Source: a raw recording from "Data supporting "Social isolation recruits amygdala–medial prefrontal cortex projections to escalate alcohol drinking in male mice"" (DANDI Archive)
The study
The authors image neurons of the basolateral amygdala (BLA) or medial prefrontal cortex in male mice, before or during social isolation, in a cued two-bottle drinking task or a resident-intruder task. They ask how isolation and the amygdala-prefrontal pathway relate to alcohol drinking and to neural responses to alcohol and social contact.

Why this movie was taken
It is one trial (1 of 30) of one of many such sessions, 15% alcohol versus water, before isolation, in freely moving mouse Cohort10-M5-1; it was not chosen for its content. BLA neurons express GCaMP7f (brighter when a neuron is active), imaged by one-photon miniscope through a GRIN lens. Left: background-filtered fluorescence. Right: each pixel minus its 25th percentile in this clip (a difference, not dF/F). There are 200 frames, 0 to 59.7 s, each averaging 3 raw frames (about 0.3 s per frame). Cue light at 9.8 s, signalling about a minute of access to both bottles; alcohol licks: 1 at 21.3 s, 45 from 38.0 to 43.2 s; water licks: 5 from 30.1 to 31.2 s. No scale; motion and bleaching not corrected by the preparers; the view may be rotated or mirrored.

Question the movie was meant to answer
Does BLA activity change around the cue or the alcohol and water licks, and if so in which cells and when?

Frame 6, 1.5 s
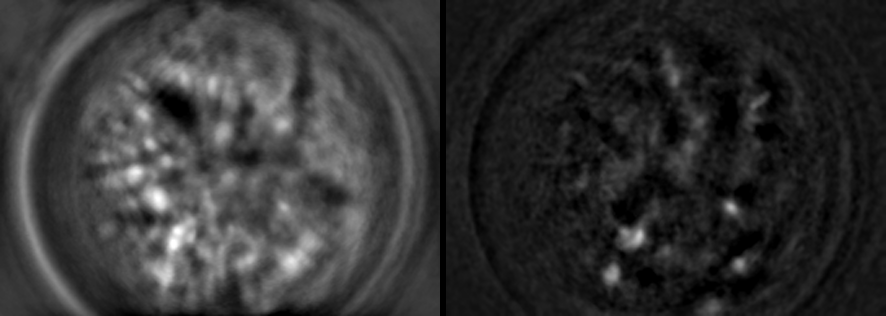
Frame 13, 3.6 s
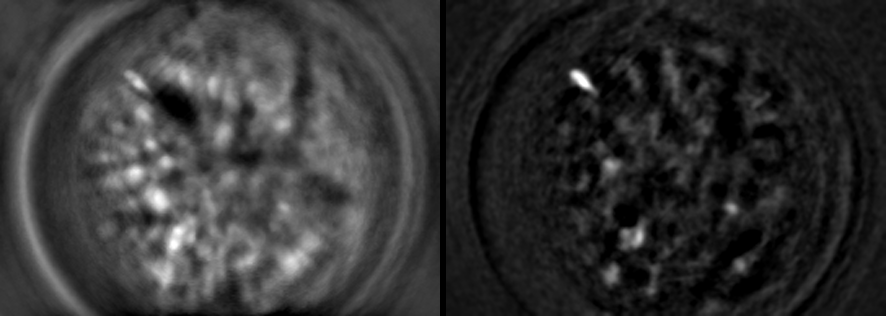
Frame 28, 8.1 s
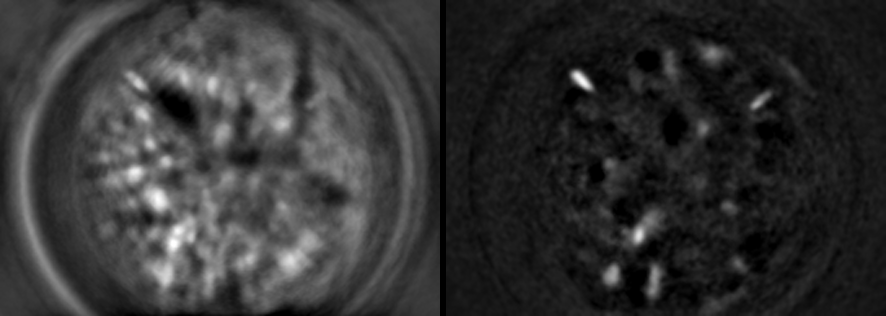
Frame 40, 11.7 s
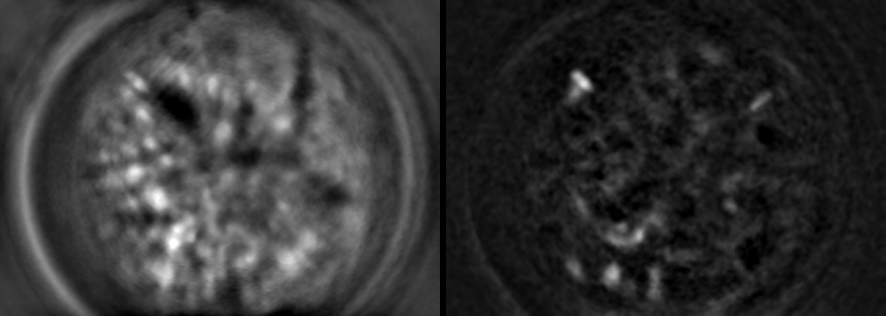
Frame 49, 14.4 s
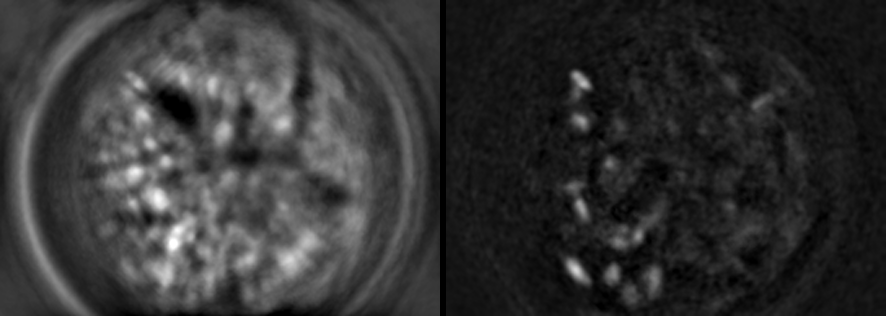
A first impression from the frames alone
Cells of the later pre-lick group appear as cell-sized dark discs before the cue, and most fill in soon after it. Seen: at about 6.6-10.2 s the difference image has round dark spots, below each pixel's 25th percentile, where the mid-field soma, the strip's far end and the compact round cell become bright at 17-20 s. A disc at the small round cell's place is already visible at 1.5-5.1 s, and another lies where a sparsely labelled margin cell brightens at about 21 s and 54 s. The mid-field and compact-cell discs are largely gone by 11.7 s. Inference: the future group may share a low state (less tonic firing or more inhibition) before the cue, so part of the post-cue rise would be recovery from a dip and not a new burst. Alternatives: slow tails raise the 25th percentile so that ordinary baseline looks dark, or the background filter leaves dark surrounds beside bright neighbours. The notes treat only brightenings.

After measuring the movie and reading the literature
Pre-cue dark cells: resting level or true dip?
Dark cell-sized spots before the cue are real cells at low fluorescence; they look darker than baseline because the reference is taken from a clip in which they are mostly brighter, and one minute of recording cannot show whether they were also being held down.

The decisive test, comparing the pre-cue level with a longer pre-trial baseline and across 30 trials, cannot be run on a one-minute clip. So the inferred dip is neither shown nor excluded.

What is seen is solid. At all 5 named places, cells sit 4.5-6.6 units below their own 25th percentile before the cue, with the shape of their later bright footprint, and motion correction does not remove them. They begin to fill in at 10.5-13.2 s in 17 of 25 disc cells, around bottle arrival, which follows the cue by 3 s.

The look of 'below baseline' comes from the processing: the right panel subtracts a percentile of the same clip, and the number of dark cells is 1, 18 or 35 of 73 at the 10th, 25th or 50th percentile. Averaging three frames cannot make a disc lasting seconds. The stored spatial filter could darken surrounds, but the footprint match argues against that for the named cells. Low fluorescence itself is not produced by the percentile: 6 of 11 pre-lick cells lie below every level after 30 s, against 10 of 62 others (Fisher p = 0.011).

That excess is what the first reader sensed, and my first reading dismissed it too readily. A control I had relied on contained the pre-cue level; with persistence measured separately, disc depth still correlates with the pre-lick rise (0.45). Yet larger rises leave larger tails, which keep the later minimum high. A simulation with flat baselines and no dip reproduces the correlation (0.49 simulated, 0.43 observed). It gives 0-4 false dips with mixed tails and 8-10 with uniformly slow ones; 6 were observed. Slow tails are thus sufficient only if several cells decay slowly.

Tail fits help in few cells. The mid-field soma settles at its pre-cue level and the strip end agrees within error, but of 25 disc cells 7 are consistent, 3 lie below their asymptote and 15 are unusable. Only 10 of 24 return to the pre-cue level, and 0 of 17 in one other movie. Three fast-returning pre-lick cells show no dip, so a shared low state does not cover the group.

A start-of-clip excess appears in 3 of 4 other drinking movies, of which one is clean. Long-lasting BLA activity after events is known in rats (PMC9638002), and the source reports a cue rise. I favour an ordinary low level shown against a raised reference (about 70%), with a true dip in some cells at about 15%. Inhibition and firing were not measured, and dark discs in this panel should not by themselves be read as inhibition.

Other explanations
1. A true pre-cue dip in some future-group cells (about 15%). For: 6 of 11 vs 10 of 62 below all later levels, and no other 3.3-s window among the six sampled gives any group dip (0 of 11 each); compact cell falls 1.17 units/s, strip end 0.42, soma 0.37 over 0-9.6 s. Against: the two settled named cells agree with the pre-cue level; three fast-returning group cells have no dip (0.3, 0.4, -1.7); the falls may be decay of earlier activity; slow tails can produce the association.
2. Lasting post-cue raised state rather than tails (about 10%; overlaps with the best explanation). Margin cell steps 81 to about 92, then 98.
3. Filter surround of bright neighbours (about 2% for the named discs): footprint match and flat annuli speak against it. One neighbour 30 px from the soma is anticorrelated (r = -0.37). Unnamed patches beside the bright rod were not tested.
4. Motion or focus (about 3%): explains the dark rim and some patches at 3-5 s; corrected and uncorrected traces of the named cells nearly coincide.

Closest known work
PMC9638002 (opened in part) is nearest: rat BLA units rise at event onset and decay slowly, some for minutes, and 7.7% decrease firing. Same: long-lasting raised BLA activity. Differs: electrophysiology in rats, no drinking, no pre-event dip in the passages read.
PMC13633117 (source, opened in part): cue-related rise, negative transients allowed for; no pre-cue dip analysis found.
PMC7815594 (opened in part): real below-baseline calcium signals in tonically active neurons and their mishandling. Differs: zebrafish and simulation.
PMC11015011 (opened in part): visual cortex neurons inactivated during a stimulus, not before it.
PMC11017743 and PMC5871355: search results only.
Left as new: only the untested possibility of a pre-cue dip in future pre-lick cells.

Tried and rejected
Withdrawn: the partial correlation of 0.04, over-controlled; the non-circular version gives 0.45. Also discounted: disc depth versus fraction of time elevated (rho 0.82-0.97 in six movies), because both contain the pre-cue level; persistence measured without pre-cue frames has rho 0.04-0.09 with depth, which does not support the tail account.
Fits for compact and small round cells give no usable asymptote. Across four BLA movies the fits are 11 consistent, 7 below asymptote, 50 unusable of 68 disc cells; other6 alone is 2, 4 and 11. One main-movie 'dip' fit, the cell at 320,167, comes within 0.9 unit of its pre-cue level later, so the asymptotes are not reliable singly. Fit offsets of up to 3.4 units with no injected dip.
Phase-correlation registration failed and was replaced, with a known-shift check.
Could not be run: longer pre-trial baseline, other 29 trials, unfiltered data.

